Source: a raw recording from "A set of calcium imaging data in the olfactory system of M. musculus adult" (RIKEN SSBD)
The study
In vivo two-photon GCaMP imaging at several levels of the adult mouse olfactory system (sensory neuron cell bodies, their axon terminals in glomeruli, mitral/tufted cells), comparing activity during nasal airflow and during odors.

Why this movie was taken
It is one trial (field anterior3, trial 2, rate 100, probably mL/min) of a series with airflow rates of 50, 100, 200 and 300 and repeated trials, collected to compare activity across flow rates. It shows mitral/tufted cell dendrites in olfactory bulb glomeruli of a living mouse. The GCaMP variant is not recorded; it brightens as calcium rises. Both panels show the same 509 x 509 µm field (1.99 µm per pixel). Left: gray fluorescence, fixed contrast, lightly smoothed. Right: dF/F against the mean of 0-9 s, 4 µm blur: black no change, red +30%, yellow +80%, white +150% or more, blue -25%, cyan -50%. There are 104 frames, 0.429 s apart, 0.0 to 44.2 s of a 45 s recording, as a 3-frame running mean. Stimulus times are not recorded; airflow onset near 13 s is only inferred from other sampled trials, and the end is unknown. No motion or bleaching correction; single sniffs are not resolved, and fast flicker or banding may be aliasing.

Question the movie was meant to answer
Does calcium in mitral/tufted dendrites change during nasal airflow at this rate and, if so, where, when and in which direction?

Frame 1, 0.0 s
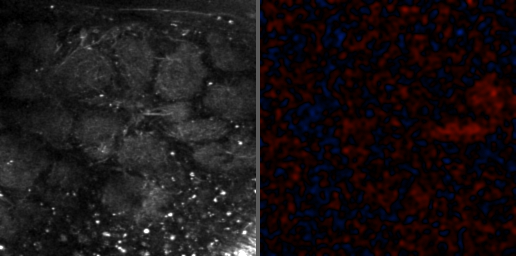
Mitral and tufted cells, the output neurons of the olfactory bulb, each send a primary dendrite into a glomerulus, where it branches into a tuft. GCaMP in those tufts makes roughly a dozen and a half glomeruli visible as rounded or flattened patches of fine neuropil. The darker seams between them probably hold unlabelled juxtaglomerular cells and vessels, and the bright strands crossing some seams are probably dendrites.

From other work, each glomerulus collects axons of sensory neurons expressing one odorant receptor. Their glutamate excites the tufts, while periglomerular and short-axon cells inhibit them, so tuft calcium reports the balance of the two. Many sensory neurons also respond to the mechanical force of air, so flow without added odor can drive some glomeruli, and inhibition may suppress others. This trial asks which tufts rise or fall at rate 100.

The system is now at rest, well before the inferred airflow onset. Most glomeruli show only speckle that ignores their borders. Two neighbours, one elongated and one rounder, sit modestly above their own 0-9 s mean, with the rise filling each glomerular territory. Tufts sharing a glomerulus thus seem to share spontaneous or breathing-linked input, though aliased breathing could contribute.

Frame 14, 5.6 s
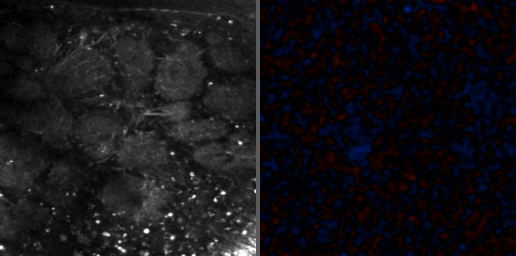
The tufts remain at rest, and no glomerulus holds a raised or lowered calcium level before the inferred airflow onset. The rise shared by the two neighbouring glomeruli fades within about a second, gone from the rounder one by 0.9 s and from the elongated one by 1.3 s. That fits the tail of one brief burst of input, with calcium then cleared from the dendrites, rather than steadily higher drive. The rounder one brightens faintly once more near 2.1-3.0 s, this time without its partner, so the two do not always share their input. It now lies faintly below its own mean, partly because those early rises are included in the mean.

Other glomeruli brighten weakly in turn, each by only a few percent: the central one at 0.4-0.9 s and another, on the far side of the field, near 1.7 s. Weak spontaneous or breathing-linked input therefore seems to visit different glomeruli one after another. The small dip now at the strand-rich edge of the central glomerulus could be slight tissue movement. The whole field also slips from just above to just below baseline across glomerular borders, which suggests bleaching or focus drift more than inhibition.

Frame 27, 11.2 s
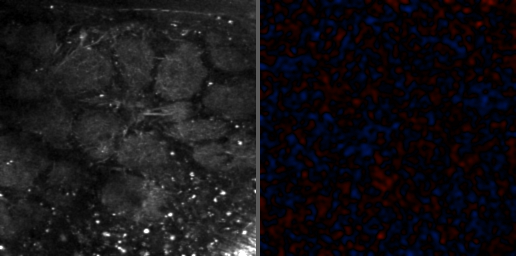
The mitral and tufted tufts stay at rest up to the last sampled moment before the inferred airflow onset. No glomerulus gains or loses calcium across its whole territory and holds it: small patches appear and fade within a frame or two, about as large as the surrounding flicker. The two neighbouring glomeruli that shared the early rise have not fired together again, so that input was probably an isolated burst rather than a regular drive. The rounder one is again faintly below its mean, too weakly to call inhibition.

The strand-rich edge of the central glomerulus dips, rises briefly near 8.6 s, then dips faintly again, which supports small tissue movement there. The field-wide slip below baseline has also recovered by about 10 s. Bleaching would not reverse, so slow focus or brain movement is now the likelier cause. This quiet baseline should make even a modest, glomerulus-shaped airflow response recognisable.

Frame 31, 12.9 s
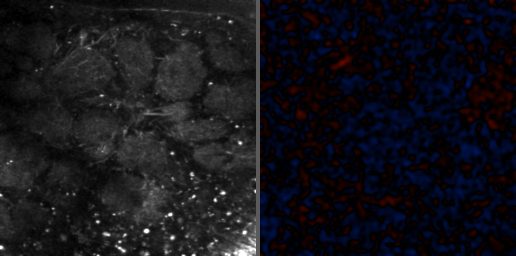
The mitral and tufted tufts are still at rest at 12.9 s, with no convincing rise or fall across any glomerulus just before the inferred airflow onset. The rounder of the two neighbours that shared the early rise moves from about -4% at 11.2-12.0 s to about +2%. That is no larger than its own swing near 2.1-3.0 s, and its elongated partner does not join it. It is therefore more likely another small spontaneous fluctuation than the first sensory input, which should excite many glomeruli together.

Much of the surrounding field dips by about 2-3% at the same time, so a uniform brightness shift cannot explain that glomerulus's rise. The dip builds from about 12.0 s and crosses glomerular borders and seams, so focus or brain movement explains it better than inhibition, as before. A short streak brightening along a strand-rich upper glomerulus is probably a shifting dendrite, although calcium in that one dendrite could look the same.

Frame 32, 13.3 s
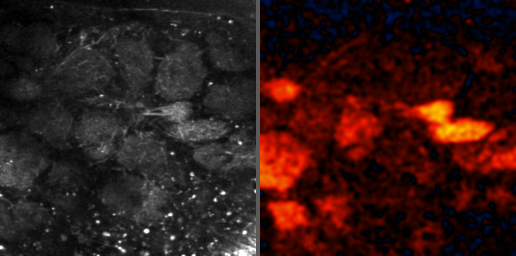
Airflow-driven input has probably arrived: within one frame, tufts in at least seven glomeruli gain calcium together, near the inferred onset. The strongest rise, about +55%, fills two touching glomeruli, one elongated and one with a bundle of strands entering it. A large glomerulus at the field edge and smaller ones on either side of it rise about +30-35%, and a central one about +23%.

Each clear rise follows a glomerular outline, as expected if sensory axons release glutamate onto all the tufts they share. The bundle brightens too, by about +24%, so calcium probably also enters the primary dendrites, perhaps with spikes. The large upper glomeruli rise only about +5%. That may reflect weaker or later drive, but because each frame takes 0.43 s to scan, parts of the field recorded earlier in the frame would also show less of a sudden onset. Glomeruli scanned at the same moment still differ, as the small edge one beside the upper glomeruli already stands well above its row neighbours, so the drive is probably uneven. The weak rise between glomeruli could be scattered light or out-of-focus dendrites, and no glomerulus is clearly suppressed. Frame averaging probably understates these first amplitudes.

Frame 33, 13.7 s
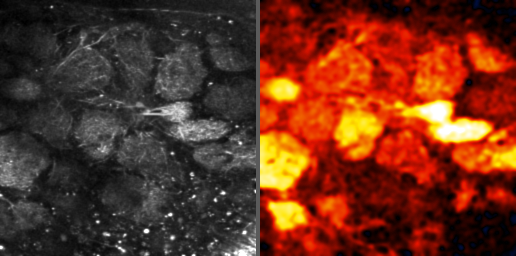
Airflow-driven excitation is now visible in most of the mitral and tufted tufts in view, to different degrees. The two touching glomeruli that led more than double their rise, reaching about +130%, with parts near the top of the scale. The large edge glomerulus, its small neighbours on either side and the central glomerulus reach about +75-90%, although a third, weaker small glomerulus stays near +40%.

Two of the large upper glomeruli, nearly flat one frame ago, now gain just over +40% across their outlines, and the one between them about +27%, so the drive looks graded rather than all-or-none. Their lag could reflect weaker sensory input or slower recruitment by local excitatory circuits. It could also come largely from scan order within the frame, and frame averaging prevents a choice.

The strand bundle and the dendrites over an upper glomerulus brighten too, supporting calcium entry into primary dendrites. The rounder glomerulus beside the leaders, one on the far side and the lower neuropil stay much weaker, which argues against a uniform brightness shift. No glomerulus is suppressed.

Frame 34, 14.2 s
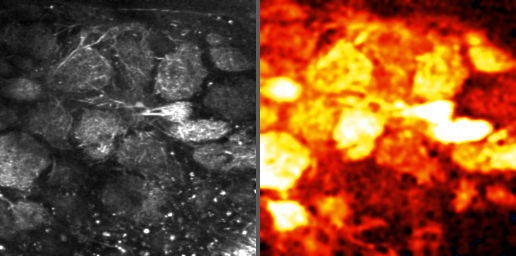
The mitral and tufted tufts are still gaining calcium, and the weaker glomeruli are catching up. Two of the large upper glomeruli roughly double to about +80 to +90%, while the one between them stays near half that. The central glomerulus and the small ones at the near edge approach +150%; the two leaders exceed the scale, so their further rise cannot be read.

The upper glomeruli gain at least as much in this step as in the last, as expected if calcium builds over continuing sensory input. Local excitation, such as from external tufted cells, could add to it; frame averaging also stretches any sudden onset over about three frames.

The central glomerulus's strand-rich lobe trails the rest, perhaps because its bright baseline dilutes dF/F or its tufts receive less input. The far-side glomerulus, the one beside the central glomerulus and the lower neuropil remain weakly driven, so recruitment is broad but selective. No glomerulus falls below baseline.

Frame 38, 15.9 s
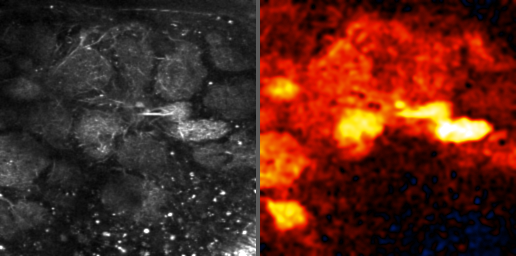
The tufts pass their calcium peak near 14.6 s and then lose calcium, so the airflow has evoked a mainly transient response so far. Two of the large upper glomeruli crest at about +95-110% and the one between them near +60%. By 15.0 s they are already falling, and by 15.9 s they hold only about +25-35%. The weakly driven glomerulus beside the central one, also fading by 15.0 s, nears baseline.

The decline is uneven. The elongated leader still holds about +130%, its strand-bearing neighbour about +90%, the central glomerulus about +80%, and the small one at the near edge about +65-70%. The large edge glomerulus, which had peaked close to those last two at about +120%, falls further, to about +45%. Input or inhibition therefore probably differs between glomeruli, beyond a shared calcium and GCaMP decay. Because the leaders' peaks exceed the scale, part of the elongated one's slow fall could be hidden signal above the ceiling. Sensory adaptation, periglomerular inhibition, a breathing pause or the end of airflow could each contribute.

The lower neuropil dips slightly below baseline in patches that follow no glomerulus, so this is not clear inhibition.

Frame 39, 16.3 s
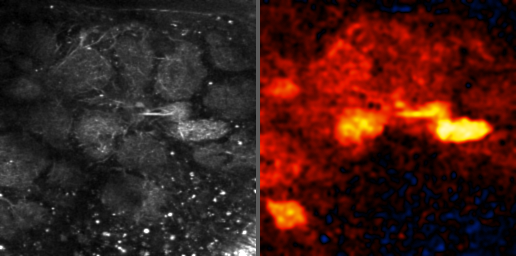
The tufts keep losing calcium in every responsive glomerulus, so clearance now outpaces entry and no second burst of input shows. The elongated leader falls to about +100%, its strand-bearing neighbour and the central glomerulus to about +55%, and the large edge and upper glomeruli to about +15-25%. The strand bundle fades with its tuft, as expected if dendrite and tuft share the activity.

The decline remains uneven. Two small edge glomeruli were close to each other at 15.9 s, yet the one beside the upper glomeruli drops to about +35% while the one at the near edge holds about +50%. One shared decay or a uniform brightness loss would not separate them, so lingering input or local inhibition probably differs, though GCaMP level could contribute.

Below-baseline speckle spreads in the lower neuropil and appears at the upper border, still without glomerular outlines. Slight focus drift is likelier than inhibition and may exaggerate the fall in weak glomeruli.

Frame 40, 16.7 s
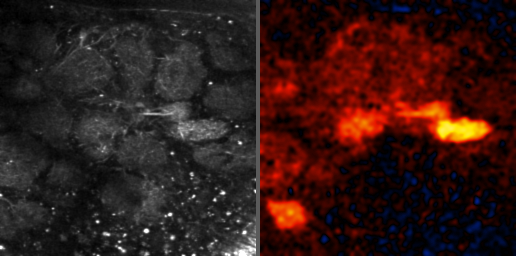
The tufts continue to clear calcium in the responsive glomeruli, with no sign of renewed input. The elongated leader falls to about +75%, while its strand-bearing neighbour, the central glomerulus and the small one at the near edge are now all near +35-40%. The small edge glomerulus beside the upper ones drops to about +20%, and the large upper and edge glomeruli to about +10-15%.

The better-resolved glomeruli lose roughly a fifth to a third of their remaining signal in this step. That pace could be largely calcium removal and GCaMP unbinding after input has weakened, though the unknown variant prevents a firm test. The near-edge glomerulus decays more slowly than the central one and has passed it, so its tufts may keep some residual drive.

Below-baseline patches now reach the weakly driven glomerulus beside the central one, but they run on into the lower neuropil without outlining it. Focus drift still fits better than inhibition, although weak local suppression cannot be excluded.

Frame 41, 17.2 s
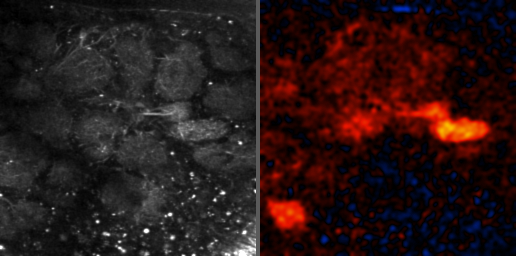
The tufts go on clearing calcium, and the decay separates the glomeruli further. The central glomerulus loses nearly half its remaining rise in one step, from about +35% to +20%. The near-edge glomerulus, close to it a frame ago, still holds about +30%, and the elongated leader about +50%. The strand-bearing neighbour falls to roughly +30%, its bundle fading too, while the large upper and edge glomeruli keep only a weak residue.

Two glomeruli starting from similar levels and parting this quickly strengthens the case for lingering input to the near-edge tufts, or stronger local inhibition of the central ones. Different clearance rates are also possible.

Below-baseline patches spread and merge in and below the glomerulus beside the central one, still without tracing its outline. If focus drift lowers the signal there by a few percent, it may exaggerate the central glomerulus's fall, so local inhibition remains unproven. No tuft shows renewed input.

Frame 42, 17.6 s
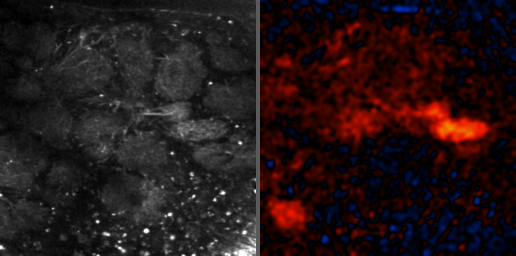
The tufts are still losing calcium, but more slowly in the leader and its neighbour. The elongated leader falls to about +40%, its strand-bearing neighbour to roughly +25% and the near-edge glomerulus to just over +20%. The central glomerulus, which lost nearly half its rise in the previous step, now slips by about a quarter, to roughly +14%. The large upper and edge glomeruli keep a weak residue of about +5-8%.

The gap between the near-edge and central tufts therefore narrows. This weakens my earlier case for lingering input to the near-edge tufts: part of that split was probably noise or focus drift. The slowing fits calcium removal and GCaMP unbinding after the main drive has weakened, though a little residual input could also slow the decay.

Below-baseline patches now extend toward the near-edge glomerulus, still crossing borders and seams, so drift remains likelier than inhibition. No tuft shows renewed input across a glomerulus.

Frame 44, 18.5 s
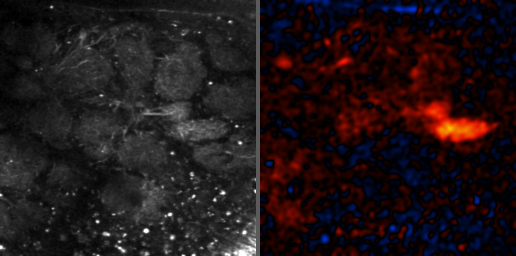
The glomeruli now part ways: the elongated leader stops losing calcium, while the weaker tufts carry on toward rest. The leader sits near +36% at 18.0 s, then edges up to about +42% by 18.5 s, and its strand-bearing neighbour levels off near +25%. Over the same interval the near-edge glomerulus more than halves to about +9%, and the central one slips to about +8%.

Passive calcium removal should keep lowering the leader, so its tufts probably receive residual or renewed sensory input, perhaps from continuing airflow. The rise is small and needs to hold, but a uniform brightness change cannot produce opposite trends. The upper glomerulus nearest the pair also keeps a faint rise across part of its outline, so it may share some drive. The near-edge tufts' rapid fall further undercuts my earlier case for lingering input there.

A compact patch in the dim upper far-side neuropil and a short dendritic strand over an upper glomerulus brighten together to about +20% locally. A few dendrites may be active there, but small movement of bright strands could look the same. Below-baseline patches persist beside the central glomerulus and along the upper border, still without glomerular outlines, so drift remains likelier than inhibition.

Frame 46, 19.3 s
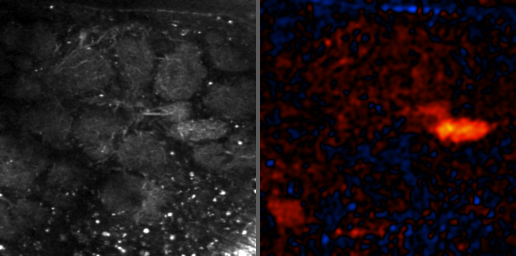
The elongated leader keeps its tufts raised at roughly +40%, while its strand-bearing neighbour resumes losing calcium, slipping from about +24% to +16% as its bundle fades. The plateau I saw the two share at 18.5 s has therefore split, so any continuing sensory input probably favours the leader, perhaps with stronger local inhibition next door. Scattered light from the leader may even supply part of the neighbour's residue.

The near-edge glomerulus stops decaying and climbs slightly over two successive frames, from about +9% to +13%, filling a compact, sharply bounded territory. The large edge glomerulus fades meanwhile, so a uniform brightness change cannot explain it. Weak renewed input to those tufts is likely, which partly restores the case I had dropped, though the rise is small and local tissue movement remains possible.

The compact patch and strand on the far upper side fade together, so whatever excited or moved them was brief. The central and upper glomeruli sink toward flicker. Below-baseline patches still cross glomerular borders, giving no clear sign of inhibition.

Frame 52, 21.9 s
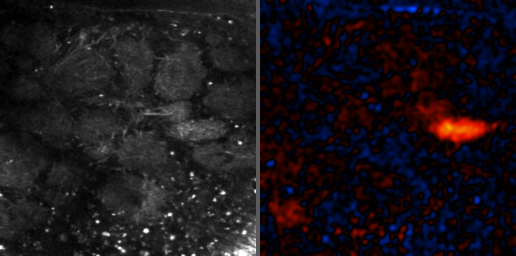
The tufts of the elongated leader hold most of their raised calcium for another 2.6 s. The signal is not flat: it slips from about +41% to +32% by 20.6 s, climbs back to about +39% by 21.5 s and stands near +36% at 21.9 s. Clearance and GCaMP unbinding alone should have kept lowering it, so a plateau now about 4 s long, with a partial recovery inside it, makes sustained and fluctuating sensory input likely. Other sampled trials at rates 100, 200 and 300 show the same dip and recovery at the same times, so the drive is probably tied to airflow that is still on. Slow local excitation within that glomerulus could help maintain it.

The near-edge glomerulus's small climb crests near +17% at 19.7 s, then fades slowly to about +10%, as expected if its renewed drive was weak and temporary. The strand-bearing neighbour settles near +10-13%, part of which may be light scattered from the leader. The nearest upper glomeruli keep a residue of only a few percent.

Below-baseline patches now spread into the other upper glomeruli and a seam beside the near-edge one. The dip in the glomerulus beside the central one briefly covers much of its territory, but also continues into surrounding neuropil, so slow drift remains likelier than inhibition.

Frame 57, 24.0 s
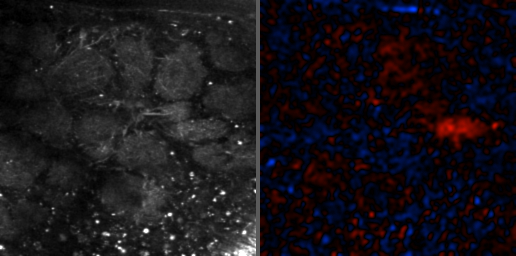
The elongated leader's tufts now lose their sustained calcium, so the input holding them up has probably weakened or stopped. They slip from about +36% to roughly +30% at 22.3-23.2 s, then drop to +24% and +14% by 24.0 s. The last step removes about 40% of the remaining signal, faster than the quarter to a third lost per frame after the main peak. In other sampled trials at rates 100, 200 and 300 the same glomerulus also begins to fall between 23.2 and 24.0 s, at very different starting levels. A shared fall time makes the end of a roughly 10-11 s airflow the likeliest cause, rather than adaptation or a chance breathing pause, although the flow itself was not recorded.

The strand-bearing neighbour fades alongside it to about +4%, consistent with shared timing of input or with less light scattered from the leader. The near-edge tufts reach flicker by about 23 s.

The middle upper glomerulus instead holds a faint rise, near +5%, across much of its outline from 23.6 to 24.0 s. Weak renewed input is possible, but so is drift. Below-baseline patches still cross borders and give no clear sign of inhibition.

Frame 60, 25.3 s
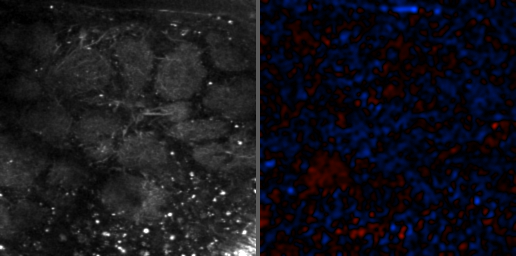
The elongated leader's tufts finish losing their calcium abruptly, so the sustained part of the airflow response is over. They fall from about +14% to near +2% by 24.5 s, then into flicker. This is much faster than the clearance after the main peak, so that earlier decline was probably slowed by residual input. Because frame averaging would spread a sudden drop over about three frames, drive may have stopped sharply, perhaps with local inhibition. The end of airflow fits best, since trials at higher rates also collapse at this moment, but it remains inferred.

A small glomerulus on the far side of the field instead gains calcium weakly, from about +3% to +5% across a compact territory by 25.3 s. Its build-up while the leader falls suggests a separate, spontaneous or delayed input, perhaps unmasked when airflow stops, though local movement could contribute. The middle upper glomerulus's faint rise breaks up. Below-baseline patches spread across borders and seams, still favouring drift over inhibition.

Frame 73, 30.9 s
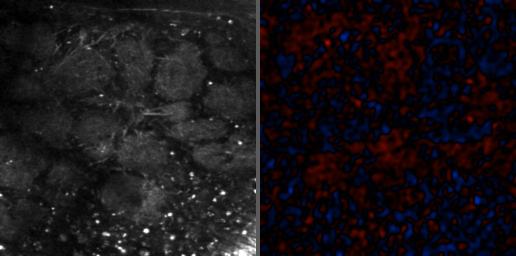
A brief, weak excitation reaches the tufts of the middle upper glomerulus after the main airflow response has ended. By 26.2-26.6 s they rise to about +7-8% across their outline while neighbours stay flat. The signal is fainter by 28.3 s, rises slightly near 29.2 s, then fades to a patchy residue. The fast rise and slower fade fit a short burst of input followed by calcium clearance. The leader does not join in, so a renewed common airflow drive is unlikely; spontaneous or breathing-linked input is more plausible.

The small far-side glomerulus holds near +5-6% throughout. Its persistence makes delayed or continuing weak input more likely than a movement flicker. The strand-rich edge of the central glomerulus rises to about +5-7% near 28.3-29.2 s and fades again. Other faint rises near the middle of the field are less sharply bounded.

The widespread below-baseline signal recedes by 28.3 s, again favouring drift. Later dips cover parts of the leader and the large upper glomerulus nearest the pair by only a few percent, and also cross the seams. Weak inhibition there remains possible but unproven.

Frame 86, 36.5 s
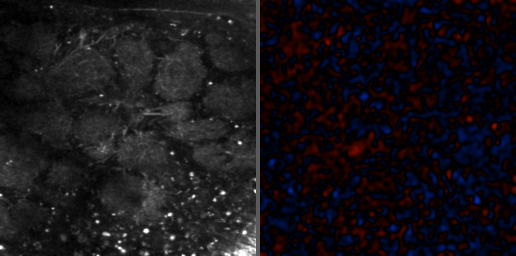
Brief, weak inputs still visit single glomeruli while the population remains near rest. At 31.3-31.7 s the tufts of the rounder glomerulus at the field edge, one of the two that were raised together at the start, gain about +5% across their territory. They are back at flicker by 32.6 s, and the elongated leader, its earlier partner, does not join in, so spontaneous or breathing-linked input is likelier than renewed airflow drive. The middle upper glomerulus rises faintly again at the same moment and fades by 33.5 s. The small far-side glomerulus keeps its weak rise near +4-5% until about 35.2 s, then loses it, so its input was prolonged but temporary.

The elongated leader stays about 1-4% below baseline throughout. Weak suppression after its strong response is possible, but its baseline includes the early burst and the offset is close to the drift of the field. The rounder glomerulus dips further, to about -5% near 34.3 s and deeper than its surroundings. That could be a lapse in spontaneous input as easily as inhibition.

A compact rise in the dim upper far-side neuropil at 34.8-35.6 s returns where one appeared at 18.5 s. Recurrence at one spot fits a small group of active dendrites, though movement of a bright strand remains possible.

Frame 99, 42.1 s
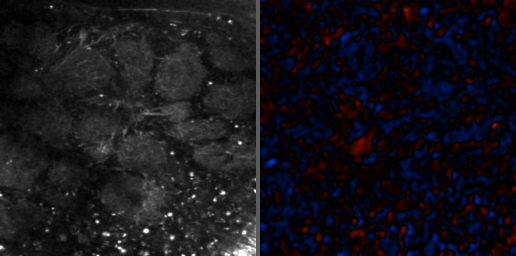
The tufts remain near rest, and neither the elongated leader nor its strand-bearing neighbour regains calcium, so no second population-wide airflow response has appeared by 42.1 s.

The clearest activity is confined to the strand-rich edge of a glomerulus near the middle of the field. It is raised at 36.5-37.3 s, by about +6-7% with a core near +15%, and fades by 38.2 s. By 42.1 s it returns as a compact patch of similar strength, while the rest of that glomerulus stays close to baseline. A few dendrites entering there could be receiving brief inputs or firing. However, shared sensory input should fill more of the glomerulus, and bright strands are sensitive to small shifts. This is probably the edge that dipped and rose before airflow, so tissue movement remains at least as likely.

Below-baseline signal spreads through several upper glomeruli and their seams at 39.5-40.3 s, then partly recedes. This reversible, border-crossing dip again fits focus or brain movement better than inhibition, and it weakens the case that the leader's own late dip was suppression. The rounder edge glomerulus dips alone to about -5% at 41.6 s and recovers within a frame, as its spontaneous swings have done before.

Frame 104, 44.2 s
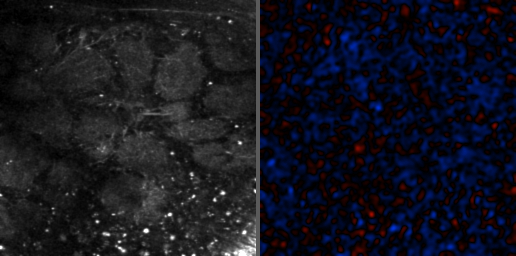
The tufts end the recording near rest: no glomerulus gains calcium across its territory, and the two leaders show no second airflow response. The patch at the strand-rich edge near the middle of the field fades steadily from 42.1 s into flicker by about 43.3 s, and only a small spot is back at 44.2 s. It never spreads through its glomerulus, so shared sensory input is unlikely; a few active dendrites or slight tissue movement could explain it.

A shallow dip spreads from about 42.9 s through the upper glomeruli, parts of the elongated leader and the seams between them. Because it ignores borders, focus drift again fits better than inhibition.

Over this trial, then, airflow at rate 100 probably drove a broad but graded excitation from about 13.3 s, peaking near 14.6 s and sustained to about 24 s mainly in the leader. No suppression was clearly shown, though weak inhibition could be hidden by drift. One trial cannot show how the response depends on flow rate.

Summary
Sensory axons carrying one receptor type excite the mitral/tufted tufts of one glomerulus, while local interneurons restrain them, so tuft GCaMP reports the resulting calcium. Until about 13 s the tufts stayed near rest, apart from weak, brief events such as the rise of about 8% shared by two glomeruli at 0.0 s. At 13.3 s many glomeruli gained calcium together, led by two touching ones at about +55%, and by 13.7 s most of the field had joined to different degrees. The response peaked near 14.6 s, with the leaders beyond the +150% scale limit and the large upper glomeruli near +60-110%. Most tufts then cleared calcium over about 3 s. The elongated leader instead held about +32-42% from 18 to 22 s, was still near +30% at 23.2 s, and dropped to flicker by 24.5 s. A near-edge glomerulus rose again weakly, to about +17%, around 19.7 s. Later activity was mostly below +10% and confined to single glomeruli, and the tufts ended near rest at 44.2 s.

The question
The movie answers this largely. Calcium in mitral/tufted tufts clearly changes, and the direction is upward: 13.3-14.6 s shows a strong rise following glomerular outlines, broad but graded, and 15.0-17.6 s shows its uneven decay. Only the elongated leader stays strongly raised until about 23 s. No suppression is established: most below-baseline signal crosses borders and seams, as at 24.0 and 44.2 s, and drift could hide weak inhibition. The rounder edge glomerulus dips by about 5% at 34.3 and 41.6 s, but this may only be a lapse in spontaneous input. The link to airflow is probable. Flow times were not recorded, but five other sampled trials start within the same frame, and those at 100, 200 and 300 end at about 24 s, suggesting a flow of roughly 10-11 s. This trial alone cannot show flow-rate dependence, or separate mechanical drive from odor traces in the air. In rats, deodorized nasal airflow alone can impose a respiratory rhythm on mitral/tufted firing (PMC3027679), so mechanical drive is plausible.

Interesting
1. The elongated leader sustains calcium while its touching neighbour, matched at onset, decays. Two other trials at 100 repeat this. The leader does not sustain in one trial at 50, and it holds about +100% in single trials at 200 and 300, where several more glomeruli stay raised. Sustained drive may therefore have a flow threshold that is lowest in the leader. Its sensory neurons may adapt less, or local inhibition may be weaker. With odors, sustained and adapting calcium closely tracks glutamate input (PMC8059884), which favours input. The difference is clear; its cause is uncertain. Repeated trials with logged flow and breathing, plus glutamate imaging at the same tufts, would test whether input itself persists.

2. The large upper glomeruli seem to lag the leaders by about one frame, near +5% at 13.3 s but clear at 13.7 s. Weaker sensory input or slower recruitment through external tufted cells could explain this. So could scan order: in every sampled trial the first visible rise grows steadily from one side of the field to the other, as expected if a sudden onset falls within a 0.43 s scan. I am therefore unsure the lag is biological. Faster, unaveraged imaging of sensory terminals and tufts, or scanning in the reverse direction, would separate these.

3. The strand bundle brightens and fades with its tuft (13.7, 17.2 s), so primary dendrites probably share the calcium signal, perhaps through spikes. I am fairly sure of the co-variation, but not of spikes; scattered tuft light may add. Sparse labelling with simultaneous somatic recording, or local sodium-channel block in the mitral cell layer, would test this.

